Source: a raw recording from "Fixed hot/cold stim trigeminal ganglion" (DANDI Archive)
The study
Larval zebrafish are imaged by two-photon microscopy while flowing water is warmed and cooled in a fixed sequence, to ask how head somatosensory neurons respond to hot and cold.

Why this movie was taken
It is one of many recordings, not chosen for what it shows: fish 42, 5 days old, nac -/-, plane index 1, aimed at the trigeminal ganglion. Neighbouring brain and ganglia may be in view; nothing is labelled. Elavl3-H2B:GCaMP6s marks neuronal nuclei, brighter when calcium rises; 'vglut' in the file name may mean a second label. Single grey panel, one plane, 198 frames, each averaging 5.4 s, so brief events are blurred; 0.434 µm per pixel (about 167 µm across), fixed contrast, no motion or bleaching correction. Tissue shifts sideways or in depth can mimic activity. Water: 24.5 °C at 0 s, 18.5 at 77 s, 25 at 104 s, 30 at 160 s, 28.6 at 194 s, peak 33.8 at 225 s, about 32 from 248 to 308 s, cooling to 18.5 at 413 s, about 18 until 498 s, 25 from 540 to 623 s, 32 from 662 to 728 s, 25 at 808 s, 24 at 869 s, 18 from 922 to 971 s, 28 from 1006 to 1023 s, 25 at 1052 s, 32 at 1073 s.

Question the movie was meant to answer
Does nuclear calcium signal change with water temperature, and if so in which cells and when?

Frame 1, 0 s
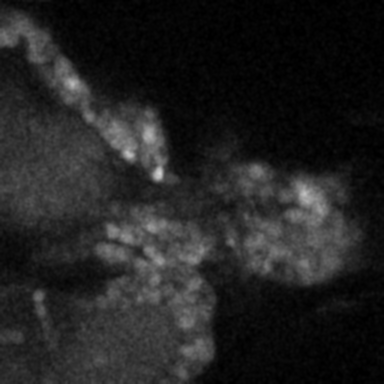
The rounded cluster of neurons lying outside the brain is probably the trigeminal ganglion, whose cells sense touch, heat, cold and irritants across the head. Each sends one branch to free endings in the skin and another into the hindbrain. In other work, warmth or noxious heat opens channels such as TRPV1 in some of these endings. The resulting spikes let calcium into the soma, and it spreads to the nucleus, where H2B-anchored GCaMP6s brightens with slow rise and decay. The neighbouring brain shows packed neuronal nuclei bordering dim, nearly nucleus-free regions that are probably neuropil, where axons and dendrites meet. Its neurons could respond through trigeminal input, or through arousal and movement.

The experiment asks which cells follow warming, cooling, absolute temperature or the rate of change.

At 24.5 °C, before the first cooling, the ganglion shows a modest, uneven signal: a brighter group of cells sits near one edge, while most of the cluster is dimmer with nuclei that blur together. A few nuclei at the brain margins are brighter still. These could be tonically active cells, but reporter expression and focal depth also set resting brightness, so one frame cannot show activity; it gives the baseline for each cell.

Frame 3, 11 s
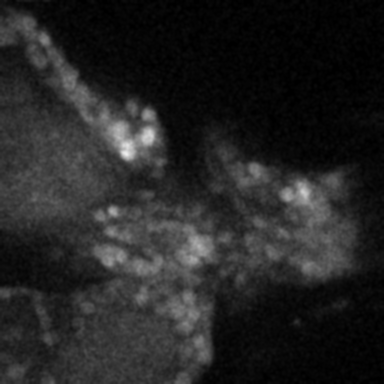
The fish's head is probably settling or moving slightly in depth, so the imaging plane now cuts through different neurons; no temperature response can be read from this interval. Both the brain and the ganglion rearrange together, stepwise at 5 s and 11 s. The bright nucleus at the tip of the brain margin facing the ganglion fades out, while its neighbours sharpen and brighten. Small nuclei come into view along the border of the next brain region, and the ganglion's bright group resolves into two distinct cells as the lower part of its outline shrinks.

Calcium entry could brighten a nucleus, but it would not redraw tissue borders or introduce whole sets of cells. The margin nuclei that gained signal may also have been active, perhaps spontaneously or with a movement, but the focal change hides this. The 0 s frame therefore cannot serve as each cell's baseline, as I suggested; that must wait until the plane steadies.

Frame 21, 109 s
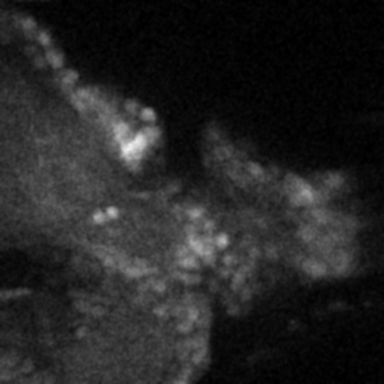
A small set of ganglion neurons probably responds to the cooling. The bright pair and two cells strung along the edge towards the brain gain nuclear signal by 60 s, and the pair peaks at 76 s, as the water reaches 18.5 °C. By 93 s, during rewarming, the pair has dropped sharply. The 11, 76 and 93 s views cut similar depths, so focus alone explains this poorly; most of the ganglion stays dim throughout. Cold-driven spiking in skin endings would load these somata with calcium, which then clears once firing slows. The transducer is unknown: zebrafish reportedly lack TRPM8, the mammalian cold channel.

Several brain neurons also become active around the cold. One nucleus at the tip of the brain margin is bright from 44 s, strongest near 49 and 76 s, then dims. As the water reaches its coldest and turns, others follow: a small nucleus at the same tip peaks at 82 s, one deeper in the brain at 76–82 s and one farther along the margin at 87 s. All were dimmer at 11 s, at a similar depth, so calcium entry is likelier than focus. They could be receiving cold input, or reflecting arousal or movement. One cooling cannot separate falling temperature from cold itself. By 109 s the plane has shifted again, so the dimness of the ganglion cells now is partly focal.

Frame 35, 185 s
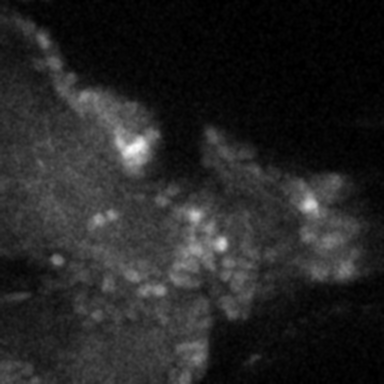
Several ganglion neurons light up during warming: at least four nuclei in the previously dim main cluster, plus a weaker one at its far end, brighten abruptly at 158 s as water nears 30 °C. The brain looks much as it did at 147 s, so a depth shift explains this onset poorly. These cells are largely separate from those that brightened with cooling, suggesting distinct warm- and cooling-responsive groups. Warmth may gate channels such as TRPV1 in their skin endings, though a movement that excites touch-sensitive cells together could look the same. The glow fills a single 5 s average and is gone by 163 s, with the water still near 30 °C. The plane jumps between those two views, so the loss is partly focal; a short shared burst fits better than slow adaptation.

From 174–180 s one cell at the edge beside the earlier bright pair lights up and is still bright at 185 s, while the main cluster recovers only weakly. The water has just turned and is slipping from 30.5 °C, so if this cell belongs to the pair, it may sense falling temperature rather than cold; its identity is uncertain. The brain margin shows only focus-linked changes.

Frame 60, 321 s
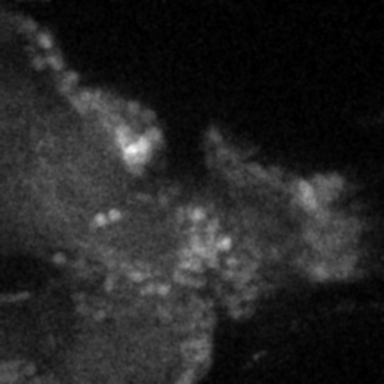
Warming towards the 33.8 °C peak recruits a few ganglion neurons, but they flicker rather than glow steadily. Two nuclei in the main cluster start to brighten by 207 s and are intense at 218 s with a third near the edge group. All dip together at 223 s, are intense again at 229 s, are dark by 234 s, and flash once more at 251 s before going dark by 256 s. The brain changes little at 234 or 256 s, so depth alone explains these losses poorly, though a local shift of the ganglion is possible. Shared bursts lasting seconds, perhaps set off by movement in the warm water, fit better than a steady heat signal that slowly adapts. Heat-gated channels such as TRPV1 could still make the cells excitable.

The edge cell that was lit at 185 s stays bright until about 202 s and fades by 212 s, once warming has resumed, which suits a cell driven by falling temperature. Between 256 and 289 s, with temperature nearly flat, two edge cells on the brain side flare in turn, one peaking at 267 s and the next at 283 s. Spontaneous firing, touch during movement or a late response to the slight cooling after the peak could explain this, so edge activity is not tied only to strong cooling. At 321 s cooling has begun without a clear new response. The brain shows no sustained temperature-linked change.

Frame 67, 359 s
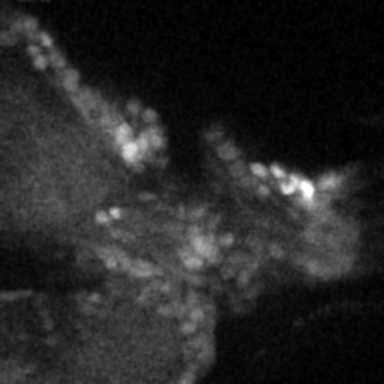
The edge group of ganglion neurons responds to cooling again, more strongly than the first time. Two cells strung along the edge towards the brain gain signal from about 327 s, only seconds after fast cooling begins and with the water still near 30 °C. The bright pair then climbs steeply through 354 s and 359 s, with a weaker rise in a cell just beyond it, while the main cluster, which holds the warm-responsive cells, stays dim. The positions match the cells active at 76 s, so this repeat restores much of the link to cooling that the flares at 267–283 s had weakened.

The water is still near 26 °C, no colder than at the start, when these cells were only modestly bright. They therefore probably sense falling temperature, or cooling relative to the warmth they had adapted to, rather than absolute cold. Skin endings may be firing faster as cooling continues, with nuclear calcium accumulating.

The plane also drifts from about 338 s, sharpening these nuclei and redrawing the brain borders, but focus alone would hardly make so selective a surge. The brain's own changes look focal.

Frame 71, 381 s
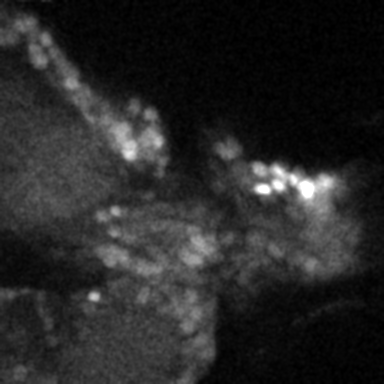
As cooling continues, to about 23 °C and below the starting 24.5 °C, the ganglion's cooling response spreads to more of its edge neurons. The bright pair's outer cell holds its intense signal and looks larger by 376 s, probably because its glow now saturates the display. A cell on the brain side, faint at 359 s, climbs to become one of the brightest by 381 s. This staggered recruitment could mean the skin endings differ in threshold, or that calcium builds up more slowly in some nuclei.

The pair's inner cell fades by 370 s, and a nucleus slightly nearer the brain brightens by 381 s. With the plane still drifting, this could be one cell recut or two different cells, so I cannot call it adaptation. The main cluster stays dim, still arguing for separate warm and cooling groups.

In the neighbouring brain, one nucleus beside the neuropil brightens steadily from about 359–365 s. It was dim at 11 s, when the plane cut a similar depth, so it is probably active, either through cooling-driven input or through arousal; drift could add to the rise.

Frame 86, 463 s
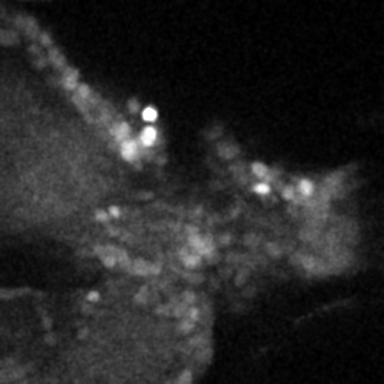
Most of the cooling-responsive ganglion neurons are adapting as the water reaches about 18 °C and stays there. The edge group remains bright through 409 s, but the middle cells fade from about then and the intense outer cell dims sharply by 441–447 s. Their skin endings probably fire less once the temperature stops falling, which supports a response to cooling itself; slight plane shifts exaggerate some of the fading. One brain-side cell stays strongly lit at 463 s, about 50 s into the cold hold, so it may signal sustained cold, although slow nuclear calcium clearance could contribute.

Brain neurons are active too, many of them late in the cooling. The outer nucleus at the margin tip facing the ganglion brightens from about 398 s and stays strong. The inner one joins it around 414–441 s, fades, and surges again at 463 s. A nucleus farther along that margin climbs to a peak near 425 s and fades by 463 s. Deeper in the brain, the nucleus beside the neuropil peaks near 400 s and again near 447 s, while a neighbour and another at the lower border light up only around 408–436 s. Several were dim in earlier views at similar depth, so focus explains this poorly. The repeated, unequal peaks suggest bursts around the arrival of cold, from thermal input, arousal or movement, rather than a steady cold signal.

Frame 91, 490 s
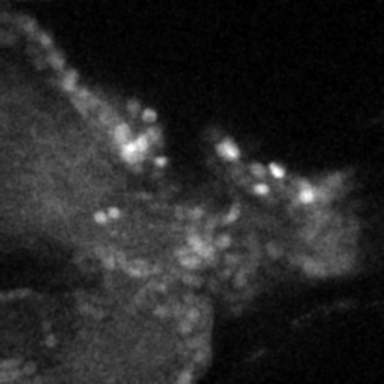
Several ganglion neurons brighten late in the cold hold, with the water steady near 18 °C, so falling temperature cannot be driving them. A cell at the brain-side end of the edge group, visible but dim until 474 s, brightens at 479 s and is intense by 485 s. A second, farther along the edge, climbs from faint at 479 s to intense by 490 s. Neither is clearly a new recruit: cells in about these positions had brightened in the first cooling or between 327 and 436 s. They may therefore be cooling-responsive cells firing again in sustained cold, or could reflect touch during movement or spontaneous firing. The plane shifts slightly, but focus hardly explains the first cell's surge.

The brain-side cell lit at 463 s stays bright, though fluctuating, over 75 s into the hold, strengthening the case for sustained cold signalling over slow calcium clearance.

At the brain margin tip, the inner nucleus drops by 474 s and the outer one fades between 479 and 490 s without moving. Their activity is therefore transient and does not track cold itself, while a small nucleus nearby brightens from 485 s, perhaps partly through focus.

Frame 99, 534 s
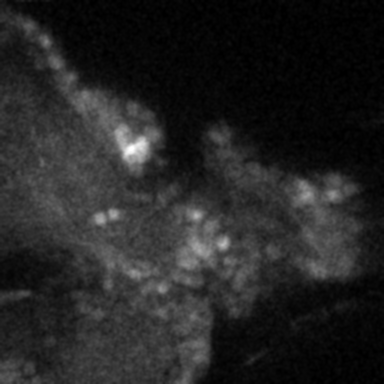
The cold-activated ganglion neurons switch off as the water begins to rewarm from 18 °C. The late-recruited cells on the brain side of the edge group have dimmed by 496 s and are largely gone by 507 s. The cell nearest the main cluster instead peaks at 496 s, then declines to a faint glow by 517 s. Brain outlines stay similar through 507 s, so focus cannot explain the early loss. Rewarming probably silences the skin endings, leaving calcium to clear from the nuclei, but the first dimming falls at or just before the turn, so some cells may already have been adapting.

The main cluster stays dim as water climbs towards 25 °C, so its warm-responsive cells probably need higher temperatures, not just warming.

The small brain-tip nucleus peaks around 496–507 s, then fades. By 534 s two nuclei in the brain region beside the ganglion brighten, but cells appearing at the ganglion's far end show the plane has shifted, so this may be focal.

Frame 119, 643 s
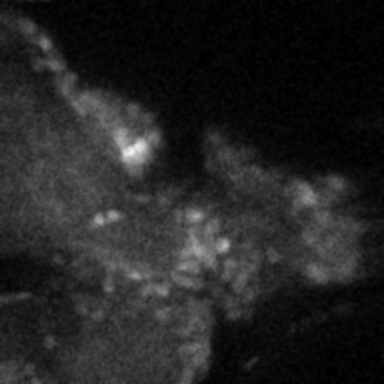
Most of the ganglion is quiet through the hold at 25 °C, but one neuron at the brain-side end of the edge group fires at least twice with no temperature change to drive it. Its nucleus is intense at 566–572 s and almost lost by 577 s, then intense in the same place at 599–604 s and lost again by 610 s. Its neighbours and the brain borders change little, so calcium entry explains this better than focus, and the rapid fall shows that nuclear calcium here can clear within several seconds after a brief burst. Spontaneous firing or touch during movement are likely. This weakens my 490 s reading of late-firing cells nearby as cold sensors, since one may be this same cell.

A cell beyond the bright pair peaks near 550 s and fades by 572 s, perhaps partly through a slight plane shift.

Warming resumes after 623 s, yet the main cluster remains dim at 643 s, at about 28 °C, consistent with its earlier response near 30 °C. The brain nuclei noted at 534 s stay bright with only modest changes, suggesting that resting brightness and focus dominate their signal.

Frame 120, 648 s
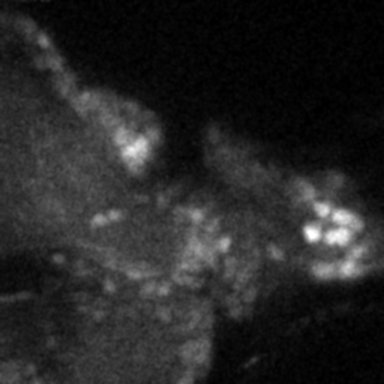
The main ganglion cluster lights up during warming again, with more neurons than at 158 s. About eight nuclei that were dim or blurred together at 643 s brighten by 648 s, as the water nears 30 °C. Four or more in the middle of the cluster are intense, and a weaker set lights up along its far margin. Brain borders change only slightly, so focus hardly explains this selective surge.

The similar temperature at both onsets suggests a threshold, perhaps where heat-gated channels in the skin endings open enough to drive spiking. The water was rising at about 0.25 °C per second both times, so warming rate does not explain the wider recruitment; the cells' longer rest in cooler water may. The cells all switch on within one 5 s average, so a movement that synchronised them is also possible.

The edge cells dim slightly, which fits separate warm and cooling groups, though a small focal change may contribute. Brain neurons show no matching response yet.

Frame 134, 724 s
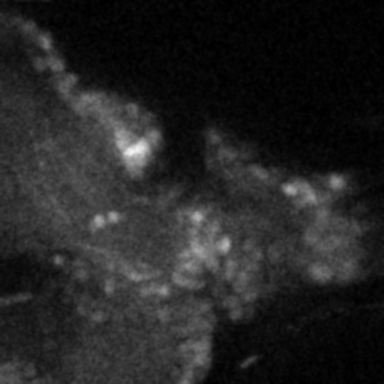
The warm-responsive ganglion neurons fall silent within about ten seconds: the nuclei that were intense at 648 s are weaker but clear at 654 s and have merged back into a dim cluster by 659 s, just before the water reaches 32 °C. A few glow faintly for one view at 681 s; otherwise the cluster stays dim through the hold. The cells therefore do not report sustained warmth. The brain outlines shift between 648 and 654 s, but hardly change as the last signal goes, so firing probably stopped, although a local shift of the ganglion cannot be excluded. So fast and shared a fall suggests a brief burst, perhaps triggered by movement, as much as adaptation of the skin endings. In other work on a nuclear GCaMP3, signal halved in about 2 s after short spike trains (PMC4244806), so clearance within one or two views is possible once spiking ends. This weakens my threshold idea at 648 s, because the cells stay quiet at temperatures above their onset.

By 724 s, two edge cells brighten, one on the brain side and one at the outer side, both on the group that prefers cooling. The hold ends only at 728 s, so this may be spontaneous firing, as at 267–283 s, or the very start of cooling; nuclei elsewhere sharpen too, so focus may contribute. The brain shows no clear response.

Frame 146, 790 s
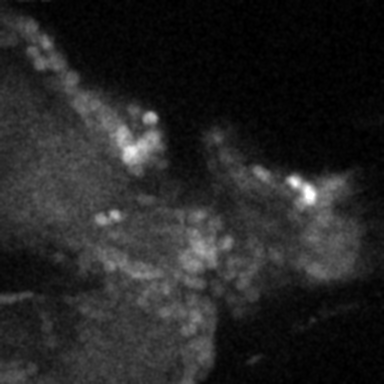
The ganglion's edge neurons again respond to cooling, while the main, warm-responsive cluster stays dim. The two cells flaring at 724 s had faded by 735 s, although slow cooling had begun at 728 s, so that flare was probably spontaneous or movement-related rather than the start of this response. Two adjacent edge cells, probably the earlier cooling-responsive pair, then gain signal by 763–768 s and become intense by 790 s, with a weaker rise in a neighbour toward the brain.

The rise begins as cooling speeds up from about 0.05 to 0.1 °C per second at 762 s, with the water still near 30 °C; at 790 s it is about 27 °C, warmer than the 25 °C hold during which most of the ganglion was quiet. This strengthens the case that these cells sense falling temperature, especially its speed, rather than absolute cold, although a required temperature drop or slow calcium build-up could add delay.

A depth shift at 790 s sharpens the brain margin, but the nucleus that brightens at its tip was dim in the similar view at 359 s, so it is probably active, well before the water is cold. The shift may exaggerate the edge cells' final surge, but their rise began earlier.

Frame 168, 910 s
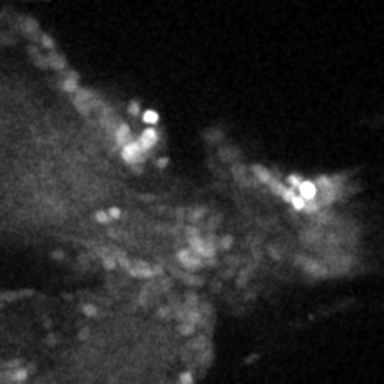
The ganglion's cooling-preferring edge neurons switch off when cooling stalls and back on when it resumes. The outer cell is intense at 828 s, about 20 s after the water levelled near 25 °C, probably through continued firing or slow nuclear calcium clearance, but falls sharply by 850 s and stays low at 871 s, near 24 °C. As fast cooling restarts, it surges by 882–888 s at roughly 22 °C, and by 910 s, near 19.5 °C, a chain of neighbours toward the brain joins it. The main cluster stays dim throughout. Quiet during near-steady temperature supports sensitivity to the speed of cooling, although thresholds probably add the later cells.

Brain neurons at the margin tip facing the ganglion are active too, but not only in deep cold. The outer nucleus peaks at 795 s, with the water near 26.5 °C, and is dim by 806 s. Faint again at 871 s, it brightens at 888 s, dips and is intense at 910 s, with its inner neighbour joining then; a small nucleus beside them peaks near 904 s. Other nuclei deeper in the brain begin to brighten by 910 s. Views at similar depth around 828–871 s show these cells dim, so focus alone explains little. Cooling input, arousal or movement could drive such bursts.

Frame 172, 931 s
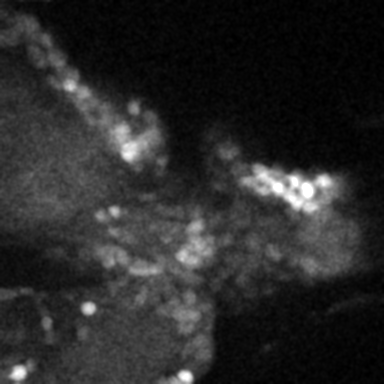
The ganglion's cooling response spreads through the edge group as the water reaches its floor near 18 °C. Several cells on the brain side, dim or blurred together at 910 s, brighten by 915 s and are intense by 920 s. They stay lit through 931 s, when one reaches near-peak signal and another brightens beyond the outer cell, which itself starts to wane. The main cluster shows only a faint, brief glow at 915 s. Late recruits probably have colder thresholds, or accumulate nuclear calcium more slowly, while the early outer cell may be adapting as cooling ends. A slight depth shift helps separate the nuclei, but hardly explains so selective a gain.

A cell between brain and ganglion brightens around 920–926 s, then fades, perhaps through focus.

In the brain, activity moves between cells. At the margin tip, the outer nucleus declines from 915 s and is near baseline by 926 s, again a transient response. Over the same seconds, nuclei deeper in the brain and at its lower border become intense. Two sit where nuclei lit up at 408–436 s, and all were dim around 822–855 s at a similar depth, so they are probably active rather than merely in focus. Their shared start near 910–915 s may mean cold input crossing a threshold, or arousal or a movement.

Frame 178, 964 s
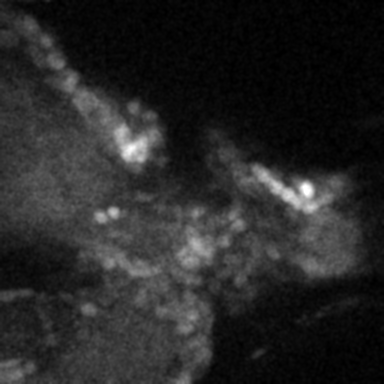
Much of the ganglion's cooling response is adapting during the hold near 18 °C, though a few edge neurons stay active. The crowded edge group of 931 s thins from 937 s, as cells toward the brain and beyond the outer cell dim, leaving by 953 s a single row of lit cells and one intense neighbour. This resembles the first long cold hold and again suggests that most skin endings fire less once cooling stops.

The survivors fluctuate rather than glow steadily: one cell in the row flares at 959 s and dims by 964 s, while the intense neighbour fades around 942–948 s and recovers by 964 s in nearly the same place. Renewed bursts of cold-driven or spontaneous firing could explain this.

The brain's response wanes too: the bright nuclei deep in the brain fade step by step from 937 s and are dim by about 953–964 s, as two of them did early in the first long cold hold. They probably signal the arrival of cold more than cold itself. The plane drifts as small cells emerge between brain and ganglion, so part of these losses is focal. The main cluster stays dim.

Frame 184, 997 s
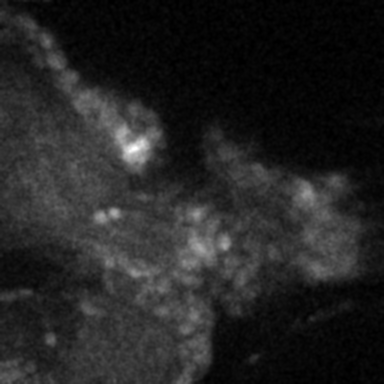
The ganglion's remaining cold-active neurons switch off as rewarming begins, as they did after the first long cold hold. The edge row stays lit through 970 s, the end of the hold near 18 °C. Its brain-side cells have dimmed by 975 s, while one cell beside the intense neighbour stands out, then is largely lost by 986 s. The neighbour itself fades from 980 s to a weak glow by 997 s. Warming probably silences their skin endings and lets nuclear calcium clear. This repeat suggests that some cells carry a sustained cold signal alongside those driven mainly by falling temperature. Slight plane drift probably exaggerates the loss.

The main cluster stays dim at roughly 25 °C, consistent with its response starting near 30 °C.

Away from the ganglion, an isolated nucleus flares at 986 s and decays by 997 s, probably a spontaneous or movement-related burst. A nucleus at the brain edge facing the ganglion brightens as nearby ones fade, so focus may explain it; the margin tip shows no clear response.

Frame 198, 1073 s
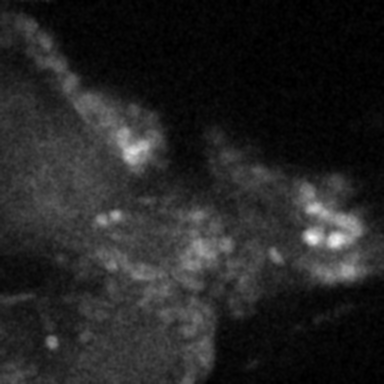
The ganglion's warm-responsive neurons fire again, strongly but with less signal than at 648 s. The main cluster is still dim at 1062 s, but by 1073 s, as water reaches 32 °C, two central nuclei are intense, with a chain of neighbours beside them and a weaker far-margin set. The brain softens slightly, so focus may contribute but hardly explains this selective surge.

The same cluster stayed dim at 28 °C (1008–1024 s), after a larger warming at nearly the same speed. This fits a threshold near 30 °C, perhaps set by heat-gated channels. The response fills only the last view, so whether it is a brief shared burst, like the earlier ones, cannot be told, and a movement in the warm water remains possible.

A cell between brain and ganglion, faint at 1046 s, also brightens; having appeared with the 648 s response, it may be warm-responsive too.

Edge cells gain only modestly at 1024 and 1062 s, without clear relation to the mild cooling between. The isolated nucleus from 986 s is bright again by 1062 s, perhaps spontaneously; other brain neurons show no clear response.

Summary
The trigeminal ganglion's neurons sense head temperature through skin endings; spiking raises calcium, reported by nuclear GCaMP6s. The ganglion showed two largely separate patterns. Neurons along the edge, extending towards the brain, brightened during cooling (60–76, 327–409, 763–828 and 882–931 s), one of them also as water slipped from 30.5 °C (174–202 s). Most faded once cooling stopped, but a few stayed active in holds near 18 °C (463–490 and 953–970 s) and dimmed around rewarming. Neurons in the main cluster flashed in brief, shared bursts near or above 30 °C (158, 207–229, 251, 648–654 and 1073 s), going dark within one or two 5 s averages even while the water stayed warm. Some edge cells also fired at steady temperature (256–289, 566–572 and 599–604 s). Brain neurons at the margin tip were active around the first cooling (44–87 s) and both deep coolings (398–479 and 888–915 s), but also at 795 s near 26.5 °C. Nuclei deeper in the brain lit up as the water approached its coldest (76–82, 408–436 and 910–953 s). Focal depth itself followed temperature, cutting one plane in warm water and another in cold, which blurs cell identity.

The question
Partly answered. Ganglion nuclear calcium does change with water temperature. The edge neurons respond to cooling, as 359 and 910 s show against the quieter 534 s. They often begin while water is above 25 °C, and follow the speed of cooling, favouring falling temperature over absolute cold. Views at similar depth, bright in cooling and dim otherwise, argue against focus, and neighbouring planes of this fish also brighten along the edge in cooling. The main cluster is active only in warm water, but its link to temperature is looser: it stayed dim near 28 °C (1008–1024 s) and for nearly all of the 32 °C hold after 659 s, while in a neighbouring plane recorded separately, what look like the same cells were bright at 28.5 °C and for about 15 s at 32 °C. A threshold with adaptation, or movement in warm water, could explain it. Individual cells cannot be followed confidently throughout, so exact cell counts and tuning remain unsettled. Brain responses repeat with cold, but movement was not recorded, so their cause is open.

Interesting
1. Warm-active and cooling-responsive neurons occupy different parts of the ganglion. This could reflect birth order, molecular subtype or the skin region served. I am fairly confident of the separation in this plane, and another fish of the dataset also lit different cells in warming and cooling. Volumetric imaging, then in situ hybridisation for channel genes and tracing of the skin endings, would test it.

2. The main cluster switches on and off together within seconds, more strongly at 648 s than at 158 s although warming was equally fast (about 0.25 °C per second). Rest in cooler water may restore the endings, or a swim evoked by warmth may excite many touch-sensitive cells at once. Confidence is low, because movement was not recorded and averages last 5 s. Faster imaging with tail tracking, ramps varying rate, rest and final temperature separately, and *trpv1* mutants would test it.

3. Brain neurons at the margin tip and deeper in the brain activate mostly transiently in cooling and fade while some ganglion cells stay lit. They could extract change from cold input, or reflect arousal or swimming. Confidence is moderate that the activity is real and low about its cause. Motion-corrected volumes with tail tracking, before and after trigeminal ablation, would separate these.

